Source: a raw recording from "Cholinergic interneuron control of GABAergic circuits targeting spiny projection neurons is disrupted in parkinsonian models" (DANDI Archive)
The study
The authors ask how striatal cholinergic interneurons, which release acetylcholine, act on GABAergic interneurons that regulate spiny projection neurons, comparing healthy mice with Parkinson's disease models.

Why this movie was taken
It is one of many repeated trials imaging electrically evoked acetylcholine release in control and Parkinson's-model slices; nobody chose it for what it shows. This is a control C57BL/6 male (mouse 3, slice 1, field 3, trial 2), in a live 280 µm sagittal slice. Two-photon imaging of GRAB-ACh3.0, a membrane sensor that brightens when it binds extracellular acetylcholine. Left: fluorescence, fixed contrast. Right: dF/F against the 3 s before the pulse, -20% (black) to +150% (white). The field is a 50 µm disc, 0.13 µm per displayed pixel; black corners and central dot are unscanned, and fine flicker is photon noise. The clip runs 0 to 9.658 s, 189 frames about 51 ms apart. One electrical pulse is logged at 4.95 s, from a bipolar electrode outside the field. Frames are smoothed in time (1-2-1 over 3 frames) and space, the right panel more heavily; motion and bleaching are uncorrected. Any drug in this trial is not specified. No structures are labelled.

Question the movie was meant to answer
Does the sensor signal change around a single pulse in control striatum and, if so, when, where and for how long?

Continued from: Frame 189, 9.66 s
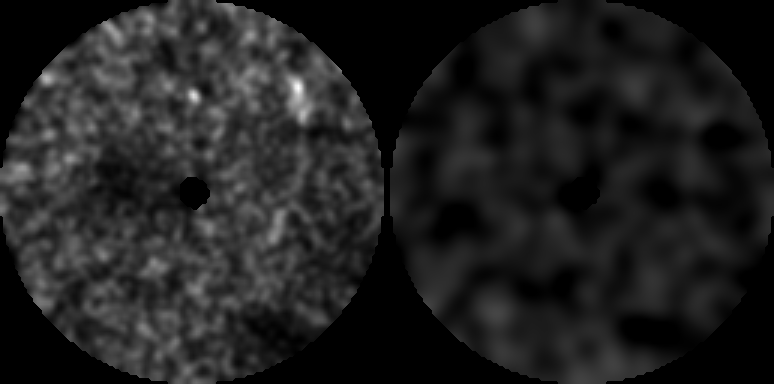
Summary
Cholinergic interneurons fill the striatum with dense axons whose varicosities release acetylcholine, which diffusion and acetylcholinesterase remove. GRAB-ACh3.0 reports what reaches cell membranes. Until just before the pulse the neuropil stayed at rest; any tonic release was hidden in the baseline. Around the logged 4.95 s pulse, acetylcholine rose across the field. The signal appeared in the centre at 4.88 s, which temporal smoothing explains, averaged about 105% dF/F near the centre at 4.98 s, and evened out at about 90% in centre and rim at 5.03 s. This centre-to-rim delay probably reflects scan timing rather than a spreading wave; two other control trials show the same order. Many axons probably released almost at once, either driven directly or through recruited interneurons. The signal then fell nearly everywhere together, with a time constant of about 0.22-0.24 s, to a field average near 58% at 5.14 s and 6% at 5.60 s. It was at baseline by 5.96 s, then drifted to about 4% below it by 9.66 s, continuing a slow decline present before the pulse that is probably bleaching. Sensor unbinding probably set much of the decay, so free transmitter may have cleared sooner.

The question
Yes: the sensor signal changes around the pulse, and the movie answers this clearly for this trial. The rise first shows at 4.88 s, strengthens at 4.93 s, peaks at 4.98-5.03 s, halves by about 5.19 s and is gone by about 5.96 s. It covers essentially the whole neuropil, but is about half as strong over the presumed soma and a second sensor-poor area at the rim. Frames before 4.88 s and from 5.96 s show no comparable event. Onset is uncertain by about a frame. The duration of free acetylcholine is answered only partly. Size varies between trials: two other controls rose by about 19% and 38%, with time constants of about 0.24 and 0.15 s, and a third trial, from this same mouse, showed no rise at the pulse. This movie therefore cannot establish what is typical of control striatum or how Parkinson's models differ.

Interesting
1. The bright spots behave in two ways. One beside the centre and one at the rim are about twice as bright as neuropil at rest and roughly double at the peak, like the tissue around them, so they are probably sensor-rich membrane rather than release hotspots. Two brighter spots gain only about 13% and 28%, suggesting autofluorescence or sensor that acetylcholine cannot reach. Confidence is moderate. Saturating the sensor with acetylcholine would separate expression from autofluorescence.

2. No field-wide dip follows the response beyond the slow drift. Tonic acetylcholine may occupy little sensor, firing may not have paused, or a pause of about 200 ms may have been hidden under the decay. The absence of a large, lasting dip is fairly certain; its cause is not. Recording interneuron spikes while imaging, and blocking muscarinic sensor binding to measure resting occupancy, would test this.

3. The decay proceeds without a sweep, which fits local clearance throughout the neuropil. Confidence is low to moderate, because sensor kinetics could mask differences and release probably extended beyond the field. In other striatal slices, inhibiting acetylcholinesterase prolongs such transients [PMC13449880], whereas one model gives diffusion the main role close to release sites [PMC8878708]. Partial acetylcholinesterase inhibition here, and a faster sensor, would help separate them.

